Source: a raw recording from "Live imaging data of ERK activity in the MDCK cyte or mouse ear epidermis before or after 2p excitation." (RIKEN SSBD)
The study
The authors use 2paRAF, an optogenetic RAF1 switch built on CRY2 fused to mTagBFP2, which absorbs two-photon light and passes the energy to CRY2. Light recruits RAF1 to the plasma membrane, upstream of ERK. ERK activity is read elsewhere as the FRET/CFP ratio of a nuclear sensor, in MDCK cysts, mouse organoids and living mouse ear epidermis.

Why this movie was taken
It is the photoactivation scan itself, aimed at one cell in a 3D MDCK (dog kidney) cyst expressing 2paRAF and the nuclear sensor EKAREV-nls. Every frame delivers 840 nm light, from time 0; baseline and follow-up are separate recordings. One plane, 30 frames, 80.5 ms apart, 0 to 2.33 s. Field 14 x 22 µm, 0.0496 µm/pixel, enlarged 8x, so blocks are raw pixels. Only a hand-drawn region is illuminated; the black surround and its sharp border are not cell edges. Grey is the mean of the two sensor channels (CFP and FRET, inferred), fixed contrast, gamma 0.8: sensor brightness, not ERK activity. About 10% of raw pixels saturate, hiding changes in flat white areas.

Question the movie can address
Does the brightness, shape or position of the sensor signal in the targeted region change during the scan, or not?

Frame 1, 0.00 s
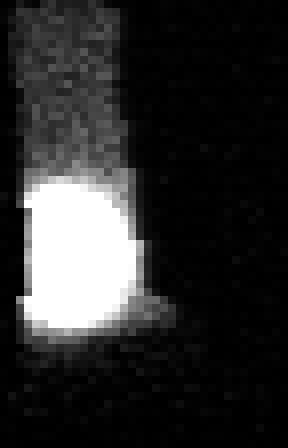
The targeted cell belongs to an MDCK cyst, a hollow ball of one layer of polarised kidney epithelial cells around a lumen. It carries a light switch and a reporter. In 2paRAF, mTagBFP2 absorbs two photons and passes the energy to CRY2, which brings RAF1 to the plasma membrane. RAF1 there should activate MEK and then ERK, and active ERK enters the nucleus and phosphorylates EKAREV-nls, raising its FRET. In a related CRY2-RAF1 system, CRY2 binds its membrane partner within seconds but nuclear ERK peaks only after 5 to 15 minutes (PMC3965503), so this 2.3 s scan probably covers the trigger and little of the reporter's response.

At time 0 the cell has concentrated EKAREV-nls in its nucleus, the saturated body about 7 to 8 µm long. The illuminated strip cuts both flanks, so only the two ends and the curved shoulders are true nuclear outline. The dim, grainy zone beyond one end is probably cytoplasm, lit by sensor not yet imported, some mTagBFP2 emission or autofluorescence. Beyond the other end the signal falls almost to background within about 2 µm although illumination continues, so the cell probably ends there, at gel or lumen. The sharp nuclear contrast suggests an intact envelope, as in interphase.

The 840 nm light is already on, so this is not a dark baseline. Neither RAF1 position nor ERK activity can be read here.

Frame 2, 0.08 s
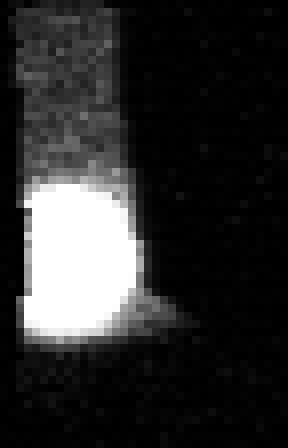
The nucleus keeps its sensor and shifts along its long axis, away from the probable cytoplasm. The end facing that zone retreats by about 0.14 µm while the opposite end advances by about 0.26 µm. Swelling would push both ends outward, and sensor leaking out would brighten the surroundings, but the probable cytoplasm stays just as dim and grainy. The flanks cannot help here, because the border of the illuminated region sets them.

A step of about 0.2 µm in 80 ms, or 2.5 µm/s, is faster than motors or the cytoskeleton usually move a nucleus. A small displacement of the whole cyst or stage, or scanner jitter, is more likely, and one interval cannot show whether it will persist.

CRY2 is probably being excited now, but 80 ms is too short to expect an ERK response. There is no visible bleaching, though saturation could hide it inside the nucleus.

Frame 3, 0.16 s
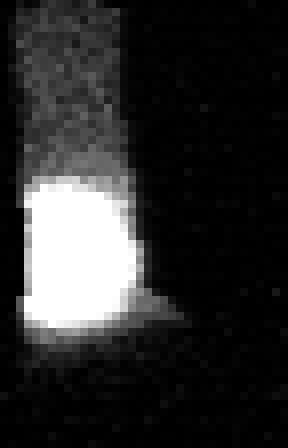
The nucleus reverses most of its shift, which makes cyst or stage vibration, or scanner jitter, more likely than the cell moving its nucleus. The end away from the probable cytoplasm draws back by about 0.24 µm and the facing end moves the same way by less than 0.1 µm. A motor-driven nucleus would be expected to keep drifting in one direction rather than turn back within 80 ms.

The dim wedge beside the retreating end loses signal as that end withdraws, as cell material carried along would. Sensor escape should instead leave brightness behind, and any brightening just beyond the nucleus is no larger than noise. The fringe along the cut flank is no dimmer, so there is no sign of bleaching, and the probable cytoplasm stays dim. The envelope therefore still seems to hold EKAREV-nls.

Nothing here reports RAF1 recruitment, which this nuclear sensor cannot show.

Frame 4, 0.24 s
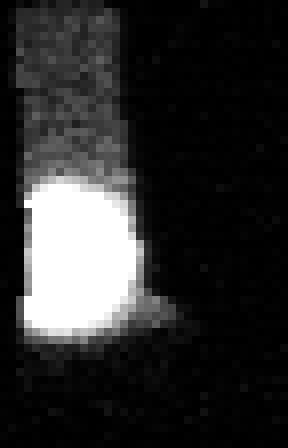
The nucleus keeps its EKAREV-nls while its end away from the probable cytoplasm moves outward again, by about 0.13 µm. The end facing the cytoplasm hardly moves, so this is a smaller and less uniform displacement than the two before it. It still continues the back-and-forth, since the same end had withdrawn one frame earlier. The wedge beside the advancing end refills with it. Bleaching should dim the whole rim, and the far rim instead brightens, so residual vibration or jitter plus photon noise fits better.

The steady contrast with the probable cytoplasm also says something about the envelope. A freely diffusing protein of this size could spread roughly 1 to 2 µm in 80 ms, so a sizeable rupture should already form a widening halo, and none appears. EKAREV-nls is probably too large to cross intact nuclear pores quickly without transport receptors. Saturation could still hide a modest loss inside the nucleus.

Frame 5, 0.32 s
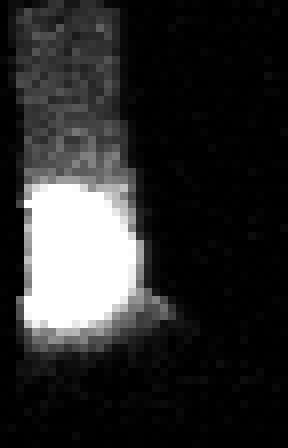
The nucleus still keeps most of its EKAREV-nls, but its edge is softer this time. The saturated part recedes by about 0.2 µm at both the end away from the probable cytoplasm and the end facing it, while the strip just outside the far end and a few patches near the shoulder brighten. Bleaching alone should dim both sides of the boundary, so a small focus shift across the curved nucleus, or movement within the frame, plus photon noise, fits better. A slight leak would also lower the inside and raise the outside, but the fringe directly facing the cytoplasm does not brighten and the more distant cytoplasm is unchanged. Whether the softening persists will help separate these.

Meanwhile, CRY2 is probably still being switched on. A cytosolic protein could diffuse several micrometres in a few tenths of a second, so binding at the membrane, rather than travel to it, may set the pace of RAF1 recruitment. This nuclear sensor cannot show that step.

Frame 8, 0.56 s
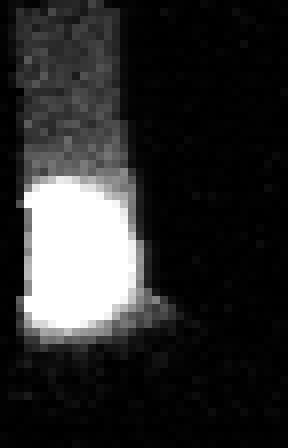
The nucleus keeps its EKAREV-nls and rocks back and forth as a unit, changing direction at every frame. It moves about 0.15 µm toward the probable cytoplasm at 0.40 s, 0.19 µm away at 0.48 s, and 0.20 µm back at 0.56 s, ending about 0.15 µm closer to that zone than at 0.32 s. Both ends move together, as in the first shifts. This fits vibration or scanner jitter, since a cultured cyst has no heartbeat or breathing and motors rarely reverse a whole nucleus so fast.

The softening at 0.32 s did not last: the excess signal just beyond the far end is gone by 0.40 s. That argues against a leak. In other cells a ruptured envelope takes roughly 10 to 15 minutes to repair (PMC13761373), and escaped sensor would then have to be re-imported. The envelope and the import gradient therefore appear unaffected by more than half a second of 840 nm light. No bleaching is visible either, though saturation limits that test.

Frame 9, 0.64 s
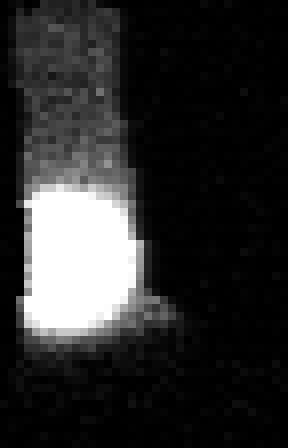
The nucleus again moves away from the probable cytoplasm, undoing the shift that ended at 0.56 s. The end facing that zone retreats by about 0.26 µm and the opposite end advances by about 0.09 µm. Both go the same way, so the nucleus is being displaced. The inequality need not mean that it shortens, because a scanned image records its two ends at different moments of any vibration. The wedge beside the far end brightens as that end advances, which fits displacement of the whole cell, or scanner jitter, better than a nucleus pulled through its cytoplasm.

The grains in the probable cytoplasm do not carry over between frames. They are therefore mostly photon noise, not vesicles or clustered protein, and their flicker is not evidence of CRY2 clustering or RAF1 recruitment.

The nucleus still retains EKAREV-nls, with no spreading halo and no visible dimming outside the saturated area. More excitation has probably accumulated on CRY2, but any RAF-to-ERK signalling remains invisible here.

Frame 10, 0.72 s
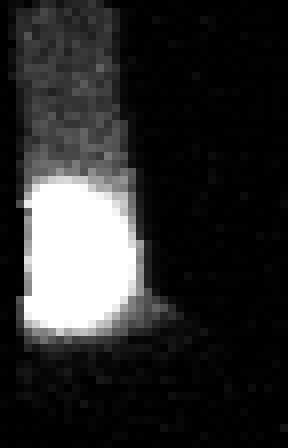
The nucleus returns toward the probable cytoplasm, cancelling the step seen at 0.64 s, so the targeted cell shows rocking with no net migration. The near end advances by about 0.27 µm and the opposite end withdraws by about 0.10 µm, the mirror image of the previous step. A nucleus that had truly shortened and then lengthened by the same amount within 160 ms would be hard to explain, whereas a vibration sampled at slightly different moments at the two ends would look like this. Cyst or stage vibration, or scanner jitter, remains the likeliest cause.

The dim wedge beside the opposite end follows the nucleus: its lower edge draws back by about 0.17 µm and it dims. Its outer edge is the border of the illuminated region, but the lower edge is a real boundary, so the wedge is probably cytoplasm of this cell or of a neighbour moving with the nucleus.

EKAREV-nls remains confined to the nucleus, with no expanding halo and no visible bleaching outside the saturated area. Nothing so far suggests that the activating light has disturbed the nuclear envelope.

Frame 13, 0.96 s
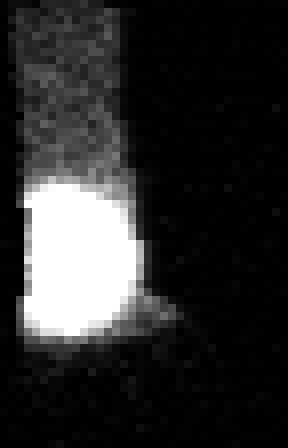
The targeted cell still holds EKAREV-nls in its nucleus as the scan nears one second, and the rocking continues without a pause. The nucleus moves about 0.21 µm away from the probable cytoplasm by 0.80 s, 0.16 µm back at 0.88 s, and 0.14 µm away again at 0.96 s, with both ends going the same way each time. It ends roughly where it was at 0.64 s, with no net migration. Direction has now changed at every frame since 0.32 s, so this is regular alternation, which vibration or scanner jitter explains better than active transport.

The probable cytoplasm shows no lasting brightening or dimming, so there is no sign of leakage or strong bleaching. The dim wedge brightens and dims in step with the displacement, which fits cell material carried with the nucleus and not leaked sensor.

RAF1 recruitment may be starting, but an early ERK response could also be hidden by the averaging: FRET lowers CFP emission while raising acceptor emission, partly cancelling in the mean.

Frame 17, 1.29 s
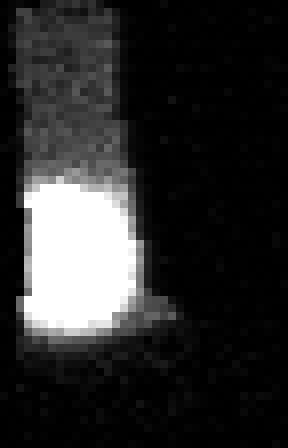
The targeted cell retains EKAREV-nls in its nucleus past the halfway point of the scan, and its rocking nearly stops. Between 1.04 and 1.29 s the nucleus moves by less than 0.1 µm per frame, where steps of 0.15 to 0.2 µm had been usual. A similar lull appeared at 0.24 to 0.32 s. A steady vibration close to half the frame rate would fade and return like this in the samples, so the lull need not mean that the cyst itself became still.

The patchy signal just outside the end facing the probable cytoplasm at 1.21 s settles by 1.29 s, whereas a ruptured envelope should keep feeding a spreading halo. By 1.29 s the far rim is dimmer than at 0.96 s while the near rim is brighter. That is what a shift of about 0.08 µm toward the cytoplasm would do, and bleaching should dim both. The cut-flank fringe is dimmer too, but only by as much as its usual flicker.

In other work, CRY2-RAF1 leaves the membrane with a half-time of about 5 minutes in the dark (PMC3965503), so RAF1 recruitment begun here could outlast the scan and drive a slower ERK response, which this movie cannot show.

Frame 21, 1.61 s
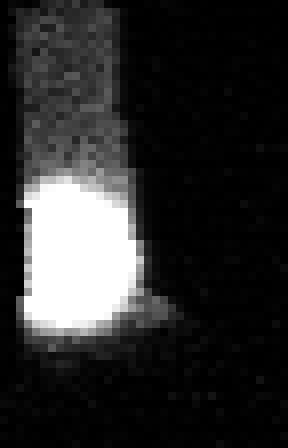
The targeted cell keeps EKAREV-nls in its nucleus, and the rocking returns. From 1.37 s the nucleus again changes direction at every frame, moving about 0.09 µm away from the probable cytoplasm, 0.12 µm back, 0.13 µm away and then 0.19 µm back by 1.61 s. The steps grow after the lull around 1.2 s, as expected for a vibration drifting in and out of step with the frame rate, and nothing accumulates in either direction.

The far rim brightens whenever the nucleus moves outward and dims whenever it returns, while the near rim does the opposite. Bleached fluorophores would not be expected to recover under continued excitation, so these alternating rims argue against progressive bleaching, and the cut-flank fringe is no dimmer by 1.61 s. Sensor signal outside the near shoulder stays within its earlier range, and the distant cytoplasm does not brighten, so there is no sign of a leak.

CRY2 probably has begun to bind its membrane partner by now, but the nuclear sensor's brightness shows no directed response to it.

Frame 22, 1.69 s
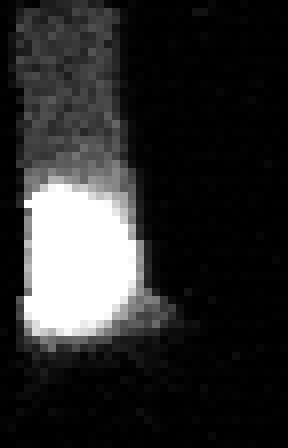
The targeted cell keeps EKAREV-nls in its nucleus, which shifts again as a unit, about 0.2 µm away from the probable cytoplasm. The near end and its rounded shoulder withdraw while the opposite end advances by about the same amount. Bleaching should pull back both ends, and swelling should push both out, so displacement of the cyst or scanner jitter still fits best, as at 0.08 and 0.64 s.

The dim wedge beside the far end brightens and its lower edge advances along the direction of the shift by about 0.3 µm. It is therefore probably cell material moving with the nucleus, although noise contributes. The gray zone left outside the near shoulder is probably blur or a sloping part of the nuclear rim, not escaped sensor, because the more distant cytoplasm does not brighten. Nothing here reports RAF1 recruitment or ERK activity.

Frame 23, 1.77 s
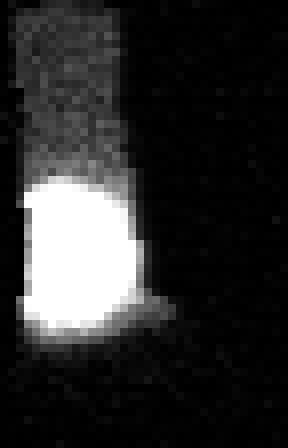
The targeted cell's nucleus swings back toward the probable cytoplasm by about 0.15 µm, reversing the shift seen at 1.69 s while keeping its EKAREV-nls. The near end and its shoulder advance and the opposite end withdraws by the same amount, so the nucleus is displaced rather than swelling or contracting. Reversal within 80 ms again favours vibration or scanner jitter over motor-driven transport.

The dim wedge beside the far end loses signal and its lower edge draws back with the nucleus. This supports cell material moving with the nucleus, though noise remains possible.

The far end dims as it retreats and nothing spreads farther out, and the probable cytoplasm does not brighten, so no leak is evident. The recovered near shoulder also argues against progressive bleaching there, although saturation hides the interior.

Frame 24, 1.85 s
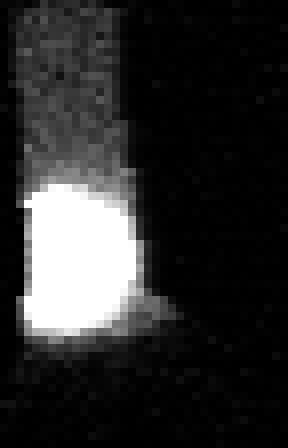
The targeted cell keeps EKAREV-nls in its nucleus, which is displaced again by about 0.15 µm away from the probable cytoplasm, undoing the step seen at 1.77 s. The near end and its shoulder withdraw while the opposite end fills outward, so the rapid back-and-forth continues, and vibration or scanner jitter remains likelier than motor-driven transport.

The flank beside the dim wedge loses a little of its saturated edge. The illuminated region cuts that flank and the dip is small, so noise or a slightly different slice through the curved nucleus is enough to explain it.

The wedge brightens and its lower edge advances, as it did with the similar shift at 1.69 s, adding support for cell material moving with the nucleus. Local leakage could also brighten it, but nothing has accumulated there across these reversals. The cut-flank fringe is dimmer in this frame; one dim frame in a flickering fringe is not evidence of bleaching. RAF1 recruitment and ERK activity remain unreadable here.

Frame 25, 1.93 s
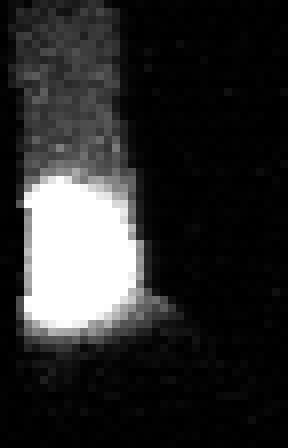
The targeted cell's nucleus returns by about 0.2 µm toward the probable cytoplasm with its EKAREV-nls still inside, cancelling the displacement seen at 1.85 s. The near end and its shoulder advance and the far end withdraws. Vibration or scanner jitter again explains this better than motor-driven transport.

The cut-flank fringe brightens back to its usual level, so its dimming at 1.85 s was flicker and not bleaching. The small loss of saturated edge beside the wedge also partly recovers.

The wedge loses some signal and its lower edge draws back with the nucleus, so it has accumulated no leaked sensor. After nearly two seconds of activating light, the nuclear barrier still appears intact; RAF1 recruitment remains unseen.

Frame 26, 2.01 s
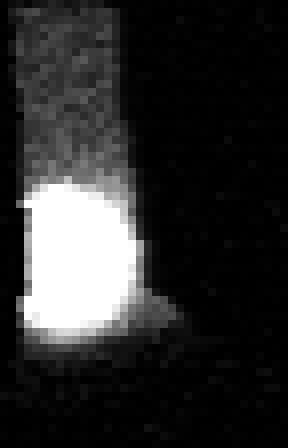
The targeted cell's nucleus shifts away from the probable cytoplasm again, by about 0.24 µm at both ends, with its EKAREV-nls still inside. The displacement has now reversed at each of the last eight frames, a repeat of about 0.16 s. Such regular alternation, close to the fastest this frame rate can capture, points to scanner timing or a vibration undersampled by the frame rate, and away from motor-driven nuclear transport. The true frequency could be higher than the alternation suggests.

The wedge brightens and its lower edge advances with the nucleus, as at 1.69 and 1.85 s. Because this recurs with the same displacement and fades on each return, the wedge is likelier to be cell material than leaked sensor. The probable cytoplasm gains no signal and the cut-flank fringe shows no consistent dimming, so neither envelope rupture nor bleaching is evident. RAF1 recruitment and ERK activity remain unreadable.

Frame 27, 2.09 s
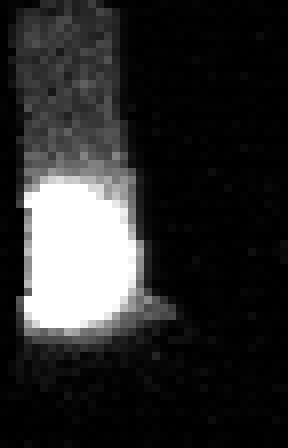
The targeted cell's nucleus swings back toward the probable cytoplasm by about 0.26 µm, the largest step of the scan so far, still holding its EKAREV-nls. The near end and its shoulder advance while the far rim withdraws and dims. This is the ninth consecutive reversal, so alternating frames continue to sample two positions. That favours scanner timing or undersampled vibration over cytoskeletal transport.

The dim wedge beside the far end dims and its lower edge draws back, again following the displacement, so leaked sensor has not accumulated there.

The near end's recovery argues against progressive bleaching at the rim, and no halo spreads into the probable cytoplasm. The nuclear barrier appears intact, while RAF1 recruitment remains invisible.

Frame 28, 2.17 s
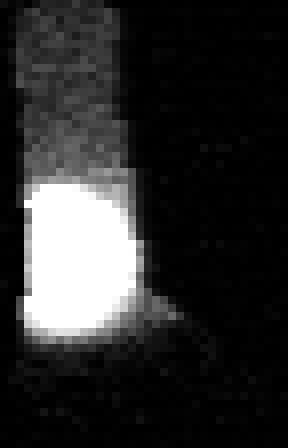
The targeted cell's nucleus shifts away from the probable cytoplasm again, by about 0.2 µm, and still holds its EKAREV-nls. The near end and its shoulder lose brightness at their edge while the far rim brightens. This tenth consecutive reversal still points to scanner timing or undersampled vibration, not nuclear transport.

The lower edge of the dim wedge advances with the nucleus once more, and the wedge tip reaches slightly farther. The flank beside it flickers without following the displacement, so there is no good evidence for an added sideways shift or tilt.

A few cytoplasmic patches near the nucleus brighten slightly, but within earlier flicker and without a spreading halo, so they are weak evidence for a leak. The cut-flank fringe is slightly brighter overall, which argues against bleaching there. RAF1 recruitment remains unreadable.

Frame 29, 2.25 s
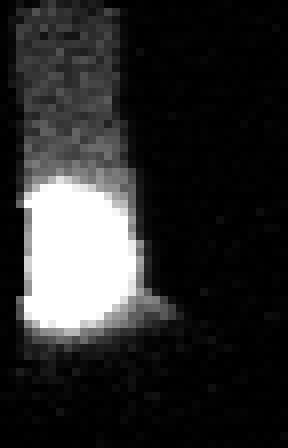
The targeted cell's nucleus swings back toward the probable cytoplasm, its EKAREV-nls still inside, for an eleventh consecutive reversal. The step is smaller than the last few, about 0.13 µm on average. The far end withdraws by about 0.19 µm and dims, while the near end advances by less than 0.1 µm. Two alternating positions, produced by scanner timing or undersampled vibration, still explain this better than cytoskeletal transport. The near shoulder gains saturated edge in places and loses it in others, so noise is added to the slide.

The lower edge of the dim wedge withdraws with the nucleus, while its side nearer the probable cytoplasm brightens. That fits cell material displaced with the nucleus better than accumulating leaked sensor.

A few pixels on the widest flank fall just below saturation, but the cut-flank fringe shows only mixed flicker, so bleaching is not established. CRY2-RAF1 recruitment remains unseen.

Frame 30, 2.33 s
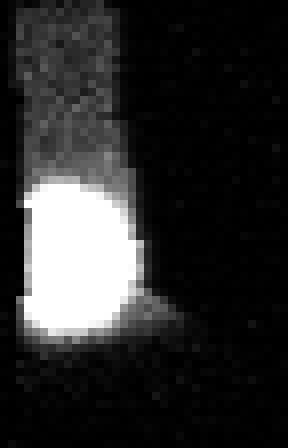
The targeted cell ends the scan with EKAREV-nls still concentrated in its nucleus, which shifts away from the probable cytoplasm by about 0.1 µm. The near tip loses its saturated edge while the far rim brightens. This twelfth consecutive reversal still fits scanner timing or undersampled vibration, not nuclear transport, and the shrinking steps resemble the start of the earlier lull near 1.2 s. A comparable organoid scan shows a much larger outline distortion repeating every third frame, so such artefacts do occur in these recordings.

The widest flank regains most of the saturation it lost at 2.25 s, so that loss was probably flicker, not bleaching. No halo spreads into the probable cytoplasm.

Over 2.33 s, the nucleus shows reversible jitter but no measurable drift (0.01 ± 0.05 µm), and the probable cytoplasm's signal changes by only -1 ± 1.5%. Unsaturated fringes along the nuclear flanks also hold steady within about 5%. CRY2 has probably been activated, but RAF1 recruitment is invisible here. Any ERK response must be sought in the follow-up FRET/CFP recording.

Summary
The targeted MDCK cyst cell carries a light switch and a nuclear reporter. In 2paRAF, mTagBFP2 absorbs 840 nm light and passes the energy to CRY2, bringing RAF1 to the plasma membrane. RAF1 there should activate MEK and then ERK, which phosphorylates EKAREV-nls in the nucleus. In a related CRY2-RAF1 system, binding takes seconds and nuclear ERK peaks after 5 to 15 minutes (PMC3965503), so this scan probably captures only the trigger.

From 0 to 2.33 s the cell keeps EKAREV-nls concentrated in a nucleus of nearly constant outline, while the probable cytoplasm stays dim. Both nuclear ends rock together, by at most about 0.26 µm between frames. The direction changes at almost every frame from the start, with lulls at 0.24 to 0.32 s and 1.04 to 1.29 s, and without a break from 1.45 s to the end. A vibration or scanner fluctuation undersampled by the frame rate explains this waxing and waning better than motor-driven transport. Softening at 0.32 s and rim dimming at 1.29 s both reversed. No spreading halo appears, so the envelope probably remains intact. RAF1 recruitment and ERK activity were not visible.

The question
The sensor signal shows no sustained change in brightness, shape or position. Position is the clearest: net drift along the nucleus is 0.01 ± 0.05 µm. Only the two ends and the shoulders test shape, because the illuminated strip cuts both flanks. For brightness, the probable cytoplasm changes by -1.3 ± 1.5%, and unsaturated fringes where the illumination border crosses the nuclear flanks change by +2 ± 4% and -4 ± 3%. A steady 10% loss shared by nucleus and cytoplasm would have been detected. The nuclear interior is saturated, so a loss confined there, or a few per cent of bleaching, could be hidden. A small opposite change in the two channels could also cancel in their mean. The movie therefore cannot say whether ERK responded.

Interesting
1. The nucleus retains its sensor during activation, suggesting that the scan does not acutely rupture the envelope. I am fairly confident about gross rupture, but not slow damage. Unsaturated imaging for an hour, with a DNA-damage stain and a no-2paRAF control, would test this.

2. Signal outside the nuclear end facing the probable cytoplasm fades over more than 2 µm, whereas beyond the opposite end it falls more than twenty-fold within about 1.6 µm. In-plane blur alone should look alike at both ends. The broader glow could be sensor awaiting import or a part of the nucleus sloping out of the focal plane; I cannot choose between them. A z-stack, an envelope marker and blocking import would separate these.

3. The dim wedge beside the opposite end has an outer edge set by the illuminated region, but its lower edge moves with the nucleus (correlation 0.82). I am fairly sure it is cell material, but unsure whether it belongs to this cell or a neighbour. The distinction matters because light reaching a neighbour could activate its RAF1 too. A membrane marker, mosaic 2paRAF expression and follow-up FRET/CFP imaging of both cells would test it.

